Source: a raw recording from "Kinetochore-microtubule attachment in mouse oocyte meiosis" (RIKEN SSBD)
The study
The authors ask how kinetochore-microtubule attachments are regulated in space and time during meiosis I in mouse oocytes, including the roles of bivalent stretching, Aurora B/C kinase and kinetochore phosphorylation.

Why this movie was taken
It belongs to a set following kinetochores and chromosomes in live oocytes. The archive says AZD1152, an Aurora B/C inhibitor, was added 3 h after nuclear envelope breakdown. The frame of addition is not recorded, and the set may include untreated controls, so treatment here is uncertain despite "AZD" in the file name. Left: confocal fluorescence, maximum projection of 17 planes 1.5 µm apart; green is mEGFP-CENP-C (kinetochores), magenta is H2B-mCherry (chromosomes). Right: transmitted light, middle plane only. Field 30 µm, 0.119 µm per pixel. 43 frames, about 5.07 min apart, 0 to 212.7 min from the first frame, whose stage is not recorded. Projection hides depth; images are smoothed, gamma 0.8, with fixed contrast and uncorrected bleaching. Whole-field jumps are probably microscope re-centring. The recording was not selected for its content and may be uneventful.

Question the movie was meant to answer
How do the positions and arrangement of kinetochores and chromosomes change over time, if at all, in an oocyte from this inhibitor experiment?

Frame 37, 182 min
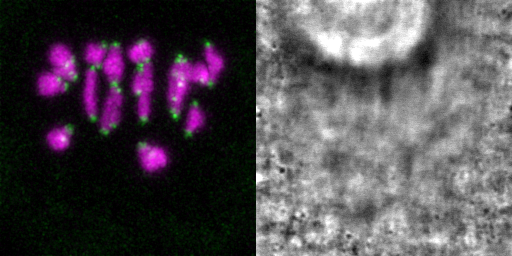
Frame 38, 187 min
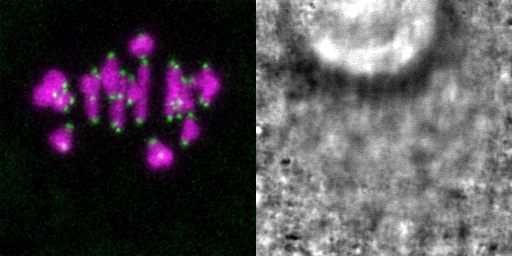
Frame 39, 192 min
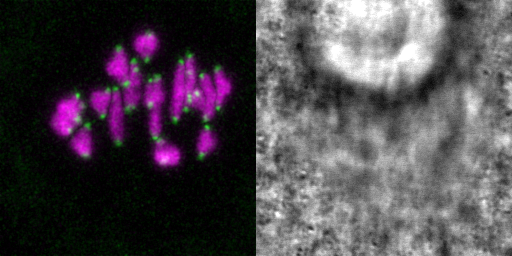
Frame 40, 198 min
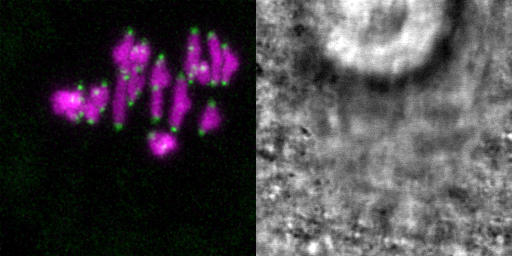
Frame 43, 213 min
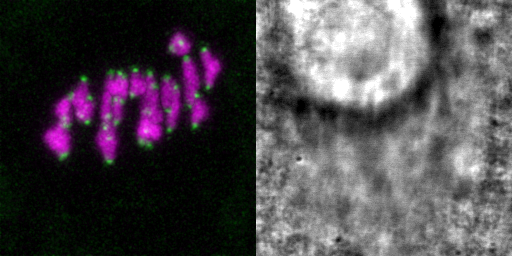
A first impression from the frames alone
A straggler may enter the band while staying attached to one pole, so that its kinetochores end up facing backwards. At 192-198 min its CENP-C foci lead and face the band. At 203 min foci lie at its sides, and at 213 min the bright rounded bivalent packed into the band has foci on its outer side, away from the band. If these are its own, the bivalent reversed its facing within about 15 min. One economical reading is that it never changed pole: lying beyond the near pole its kinetochores faced inward to it, and after its arms passed to the equatorial side they faced outward to it. That would be congression without bi-orientation, driven through the arms. The alternatives are a turn from opposed attachments in progress or overlap with another bivalent's kinetochores.

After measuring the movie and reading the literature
Late chromosome pair turns while joining the band
In one mouse egg cell, the two attachment points of a late-arriving chromosome pair had moved to opposite sides of it before it joined the other chromosomes, but whose attachment points lie on its outer side in the final crowded image cannot be told.

The tests that would decide this finding cannot be run: there is no depth, no spindle or pole label, and the recording stops at the key frame. The count is one bivalent in one oocyte.

In meiosis I, a bivalent joins the chromosome band with its two homologous kinetochores eventually pulled to opposite poles. The first reader saw a late bivalent face the band at 192-198 min and sit in it facing backwards at 213 min, and proposed that it kept one pole and entered arms-first.

The end point is real as an image: two clear foci lie outside the bright body at 213 min. The starting premise is not. In 3 of 3 frames at 192-203 min one focus lies on the band side of the chromosome and the other on its outer side, whatever band axis is assumed within -15 to +20 degrees. The right-hand focus at 203 min is best read as a neighbour's tip.

A second lower straggler, less crowded, moves from foci 1.1 µm apart to 3.5 µm, at opposite ends, over 177-192 min. So 2 of 2 measured stragglers reach opposed foci.

Some measurements go against a simple turn to bi-orientation. The separation was already 1.4-1.7 µm early, dipped, and was not monotonic; an earlier axial excursion reverted. At 208 min the leading focus is lateral. Most importantly, my attempt to assign the foci at 213 min by neighbour length failed a sensitivity test: depending on the assumed length, and on whether neighbours may be short, 'both outer foci belong to the straggler' ranges from negligible to nearly certain. I therefore do not use it.

The best explanation remains turning towards opposed kinetochores with overlap at the end (60%), then continued tumbling (25%). One-pole, arms-first entry is possible only if the kinetochores crossed one after the other (8%). Projection of overlapping chromosomes could itself give the last image. Attachment, force and pole are untested; transmitted light shows no pole.

Three sibling movies give 0 of 3 similar entries, but none contains a comparable completed entry, so this says little. Inhibitor addition, stated as 3 h after nuclear breakdown, would fall at about the end of this recording.

The source paper was readable only as an abstract. The nearest paper opened, PMC6063951, already reports bivalent rotation at this stage, and PMC12457643 describes congression to a belt before stretching. What would be new, one-pole entry, is not shown.

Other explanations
1. Continued rotation or tumbling, including in depth, without stable opposed attachment: about 25%. For: A moves from band-side (f41) to lateral (f42); non-monotonic separation; large rearrangement between f42 and f43. Against: opposed in three successive frames; the lower-left case.

2. First reader's reading, one pole throughout with arms passing first: about 8%. For: both outer foci may be its own, and the two kinetochores could have crossed one after the other (B by 192 min, A after 203 min). Against: its stated premise, that both faced the band at 192-198 min, fails; there is no pole marker. In transmitted light a granule-poor zone appears by eye to extend beyond the straggler at f40 and f43, but no pole can be located, so this is not a test.

3. Outer foci both belonging to neighbours: about 7%. For: crowding. Against: neighbours of 7-8.6 µm, above the clearest isolated long bivalent; weight 0-0.29 in a check.

Inhibitor effect: unlikely. The nuclear outline is lost at 30-35 min, so 3 h later is 210-215 min, the end of the recording (inference from supplied frames and).

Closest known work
Nearest opened: PMC6063951 (keyword passages). Bivalents rotate on the mouse meiosis I spindle at 2-6 h after NEBD, and it cites earlier reports of frequent reorientations then. Same: live bivalent reorientation in mouse oocytes, at a similar time. Differs: one marked chromosome and which homologue faces the cortex, not a straggler joining the band.

PMC12457643 (keyword passages): chromosomes congress into a prometaphase belt before elongation stretches bivalents. Same: position before bi-orientation. Differs: no single straggler in the passages read.

PMC5372006, PMC9101661 (keyword passages): mitosis reviews; congression without bi-orientation, arm ejection, and gradual reorientation during congression. Differs: mitosis, sister kinetochores.

Kitajima 2011 Cell: in reference lists only, not opened; the likeliest place for tracked examples.

What is left as new: only the unproven reading that both kinetochores stayed with one pole through entry. The turn itself is of a known kind.

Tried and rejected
Focus tracking relative to H2B centroid, f28-43; flux test (both outer foci have full flux, so no sign that they are one split kinetochore; this is neutral to favourable for both being whole kinetochores, whoever owns them). Length-based ownership, withdrawn as evidence after the sensitivity test. Axis-tilt test: opposed sides at f39-41 survive. Isolated long-bivalent lengths: none qualified in f38, 39, 41, 43, and candidates span 5.5-7.6 µm. Transmitted light for poles: none locatable. Second straggler; three other movies. Focus A at f39 was placed by hand beside a brighter neighbour tip; the detector returned only the merged peak at (155,138).

Artefacts: maximum projection can place foci of one bivalent over another and turn a rotation in depth into a change of apparent side; this could by itself have produced the f43 appearance. Five-minute sampling can hide an intermediate turn. Frame noise and repeated frames cannot explain it.

